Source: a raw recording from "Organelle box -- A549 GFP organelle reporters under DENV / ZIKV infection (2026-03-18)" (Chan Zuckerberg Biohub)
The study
Live human lung adenocarcinoma cells (A549), each well carrying one GFP-tagged organelle marker, were imaged in 3D every 6 h, either uninfected or infected with Dengue or Zika virus.

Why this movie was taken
It is one field of many in a collection covering several organelle markers and conditions; nobody chose it for what it shows, and it may be uneventful. This is Zika-infected well D3. Left: GFP-tagged VPS35, a marker for retromer / endosomes, as a maximum projection that may not span the cells' whole depth. Right: label-free phase, one plane. No channel reports which cells are infected. Four frames, at 0, 6, 12 and 18 h after the first; filming began a few hours after virus was added, and the dose is not given. 0.353 µm per pixel. Fluorescence is reduced in size, with gamma 0.7 and fixed contrast; the brightest parts can saturate. Bleaching, drift and focus are uncorrected. Cells can move, divide or detach unseen between frames. Uninfected (B3) and Dengue (C3) fields share the layout; fields of one well may overlap and are not independent replicates.

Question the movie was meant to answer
Do the VPS35 signal, and the cells' shape, number or attachment, change or stay the same over 18 h in a Zika-infected well, compared with uninfected and Dengue-infected wells?

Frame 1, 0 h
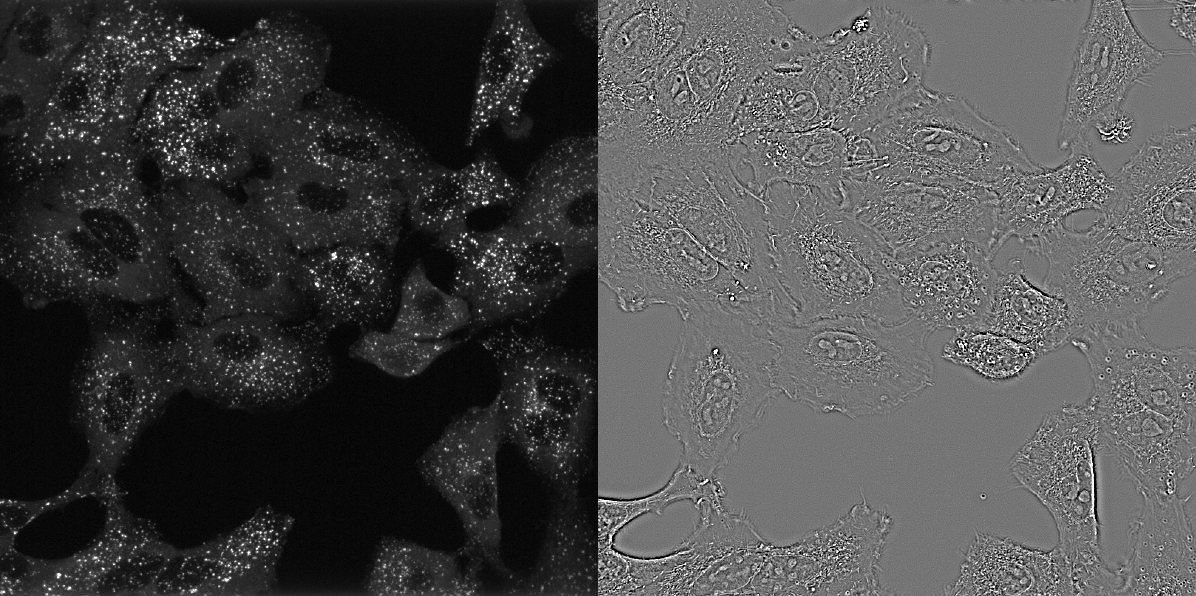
These A549 lung epithelial cells are carrying on ordinary endosomal sorting. VPS35 is the core of retromer, a complex that cycles between the cytosol and endosomes, where it helps gather cargo into tubules and vesicles bound for the Golgi or plasma membrane. The VPS35-GFP signal fits both pools: discrete puncta, probably retromer-coated endosomes, on a diffuse cytosolic haze, with darker nuclei. In several cells the puncta gather beside the nucleus; in others they spread thinly toward the edge.

In other work, Zika virus enters by endocytosis, fuses from acidified endosomes and then replicates on remodelled ER. The experiment therefore asks whether infection later disturbs retromer endosomes or the cells' adhesion and survival.

Now, a few hours after virus was added, most cells are flat and attached in a loose sheet with open gaps, and phase shows intact nuclei with nucleoli. One small blebbed body beside an elongated cell may be a dying cell or its remains. Puncta brightness already varies between neighbours. Two compact, adjoining cells have granular cytoplasm, a stronger diffuse VPS35 pool and finer puncta; they may be recently divided sisters, or stressed cells. Without an infection marker, none of this variation can be assigned to Zika, so this frame serves as the well's own starting point.

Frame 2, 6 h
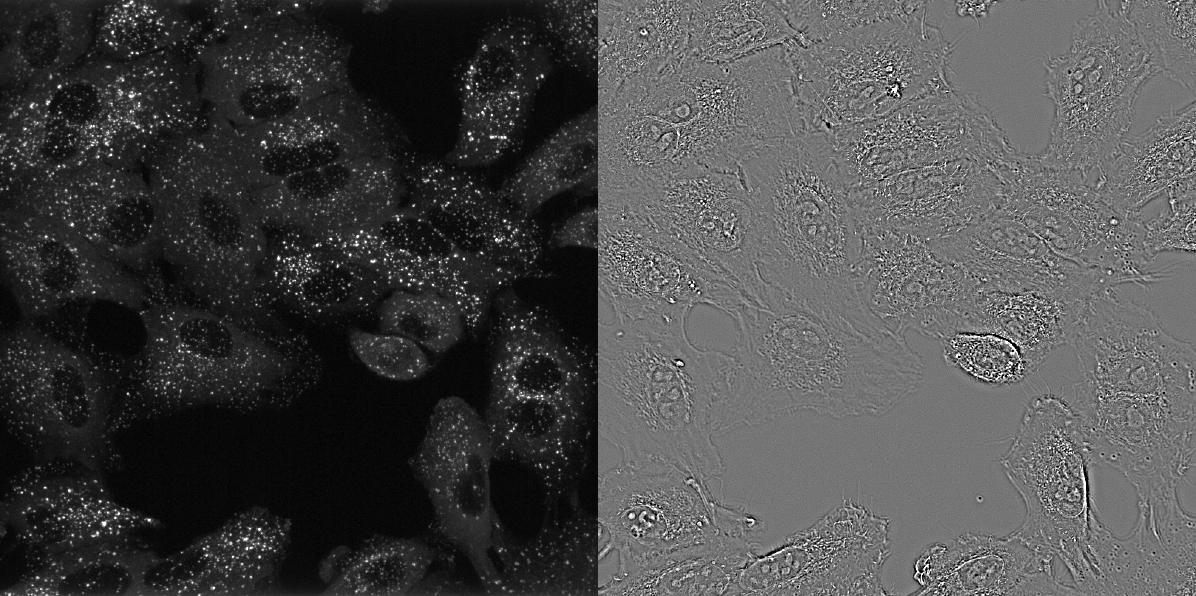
The sheet is still motile and adherent, and its retromer endosomes persist. Cells beside the compact pair have spread and shifted to close small gaps between them, while the large central gap stays open. The isolated elongated cell has broadened, and its VPS35 puncta are spread through a wider cytoplasm. A short row of evenly spaced puncta there may be one endosome moving while successive planes were taken, rather than a chain of endosomes.

The two compact cells, in contrast, have drawn in their angular edges and rounded up, the lower one most. They keep fine VPS35 puncta on a strong diffuse pool, which thicker cytoplasm could explain without more protein. Newly divided A549 cells would usually have respread by now, so the recent-sister reading looks weaker and weakened adhesion or stress more likely. Both remain attached with discrete puncta, so neither looks dead. Most neighbours look healthy, and nothing here ties the rounding to Zika.

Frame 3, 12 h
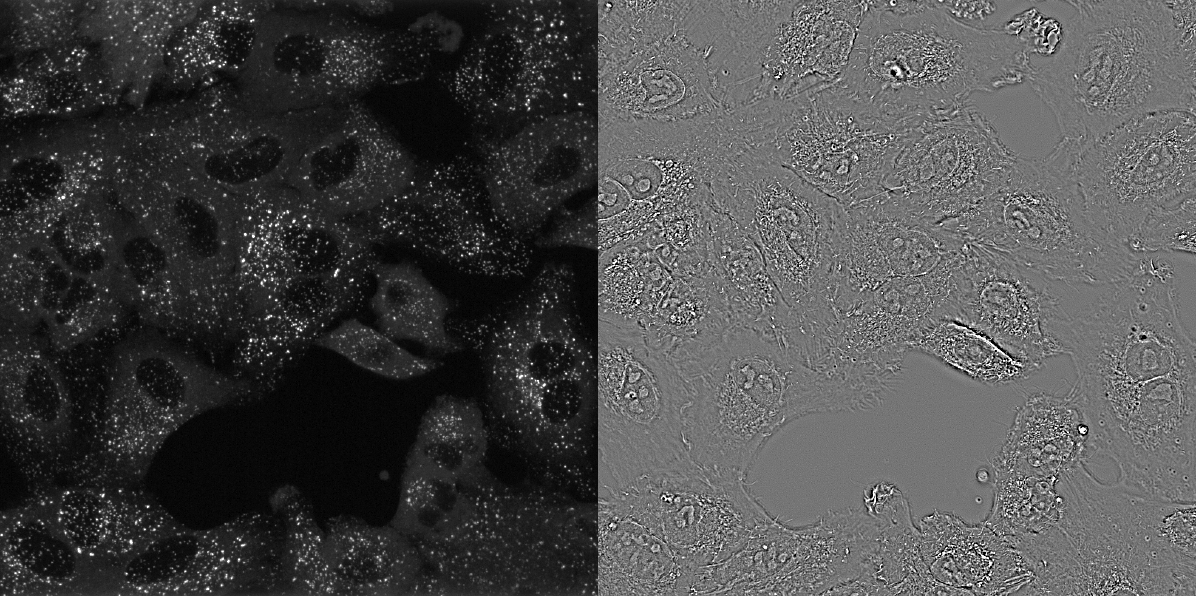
The sheet is still growing and closing its gaps. Cells bordering the large central gap have advanced from the left and below, cutting its open area by about a third since 6 h, and that margin is now smooth and concave, probably held under actomyosin tension. On the gap's far border, where one narrow cell stood at 6 h, two compact neighbours now sit, each with VPS35 puncta gathered beside its nucleus. They are probably its daughters, although the division itself fell between frames. The isolated elongated cell has not divided; it keeps one nucleus and has flattened further to meet its neighbours.

The compact pair has regained pointed, spread outlines, so my earlier suggestion of lasting stress or weakened adhesion now looks less likely; the rounding was reversible. Their diffuse VPS35 pool has eased only slightly as they spread, so thickness probably contributes, but it remains about half again the field's typical level, so more cytosolic VPS35-GFP is also possible.

Elsewhere, discrete retromer puncta persist, with cell-to-cell variation as before. Two blebbed bodies with dim, diffuse VPS35 may be dying cells or remnants, but similar bodies were present earlier. I see no field-wide endosomal collapse or detachment to suggest a Zika effect.

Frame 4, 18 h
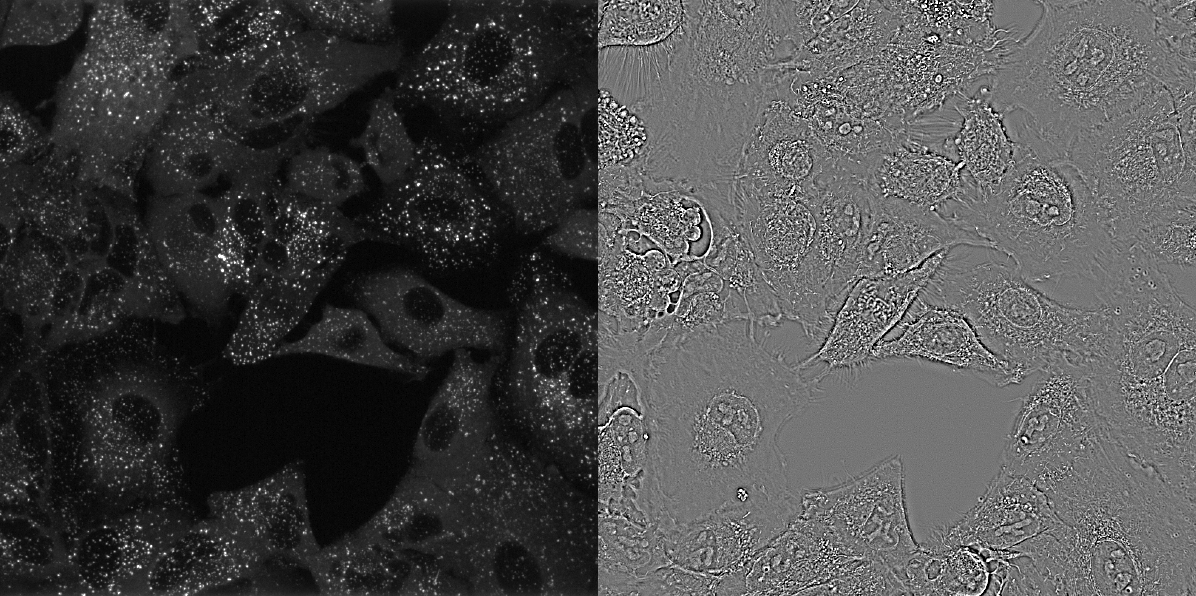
The sheet is remodelling more strongly now, with division, spreading and local retraction occurring together. Near the upper centre, two small granular cells with VPS35-bearing cytoplasm are joined by a short refractile bridge, probably a midbody, so they are most likely new daughters; fibres trailing from one fit earlier mitotic rounding. Just beside them, two cells with small, similar nuclei flank another such bridge and may be a second, more fully spread pair.

The central gap has stopped shrinking, but its smooth margin has become angular: a pointed cell reaches in from below and a puncta-rich cell stands out as a tongue along the upper edge, where space has opened around it. Any tension holding that margin was therefore not lasting. The upper member of the compact pair has flattened broadly and its haze has thinned, as lost thickness predicts, while the lower stays narrow. The probable daughters at the gap have elongated and spread.

Elsewhere, contacts have loosened. Space has opened at the upper left, beside a cell with retraction fibres. On the left, a thickened cluster has lobed edges bounding smooth clefts, and could be crowded, retracting or stressed.

Retromer puncta persist throughout. Their share of the VPS35 signal has slipped from roughly 30 to 27%, partly because a hazy cell has spread widely, so endosomal recruitment has not collapsed. The patchy shape changes could include early Zika damage, but uninfected fields must show whether they exceed normal turnover.

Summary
VPS35 is the core of retromer, which cycles between cytosol and endosomes and, in other work, sorts cargo toward the Golgi or plasma membrane. The discrete VPS35-GFP puncta seen here are probably retromer-bearing endosomes, over a diffuse cytosolic pool. At 0 h the A549 cells formed a loose, attached sheet, and their puncta already differed in brightness and clustering. By 6 h neighbours had spread, while two compact cells with strong diffuse VPS35 rounded up. By 12 h that pair had respread, two probable daughters stood in place of a single cell bordering the central gap, and the gap had lost about a third of its area behind a smooth concave margin. By 18 h the gap had stopped shrinking and its margin was angular. Two granular cells near the upper centre were joined by a probable midbody, so division continued. Elsewhere contacts loosened: a cell at the upper left bore retraction fibres, and a cluster on the left had thickened and lobed. Puncta persisted in all four frames.

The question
VPS35 stays punctate from 0 to 18 h, with no field-wide dispersal, enlargement or collapse of endosomes. The punctate share of the signal slips from about 32 to 27%, and from 29 to 27% in a second field of this well. It is flat in two uninfected fields (31 to 32% throughout) and two Dengue fields (26 to 28% at both ends). The drop is small, partly reflects one hazy cell, and these few fields come from one well per condition, so it is only suggestive.

Cell cover rises from about 59 to 70% here and also rises in every comparison field, so no mass loss appears. Uninfected cells at 18 h likewise include retracted, dark-rimmed cells with open clefts, so most of the patchy retraction here needs no infection. I found no close match for the lobed cluster in the two uninfected fields, but it is a single case. In other work, A549 cells infected with Zika at one infectious unit per cell began rounding near 24 h and had detached by about 60 h (PMC9431523), so this movie may end before overt damage. Infected cells are not identified, and the uninfected 6 h frames are missing, so a Zika effect on VPS35 is neither shown nor excluded.

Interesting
1. The compact pair keeps a strong diffuse VPS35 pool in all four frames, thinning as the cells spread. An uninfected field holds a similar compact, granular, hazy cell, so infection is not required. The two may be sisters sharing high expression, or may hold more retromer off membranes. I am confident of the persistence but not the cause. Photobleaching recovery, total GFP per cell and a membrane-bound fraction would test this.

2. At 18 h a broadly spread cell near the upper left also shows strong haze, beside the retracting cell; it is probably the hazy cell that lay at the top edge at 12 h. It keeps bright puncta, so it may be another high expresser rather than a cell losing retromer from endosomes. My confidence is low. Frequent imaging followed by Zika envelope or NS protein staining would separate these.

3. At 18 h the area near the upper centre contains rounded, vacuole-like bodies. The largest lie at the edge of a nucleus-like area low in VPS35 and may be nucleoli; small bright granules were already nearby at 12 h. Zika can cause ER-derived vacuoles in other work (PMC6971992), but lipid droplets or endosomes are equally possible. My confidence is low. ER, lipid and LAMP1 markers with infection staining would identify them.

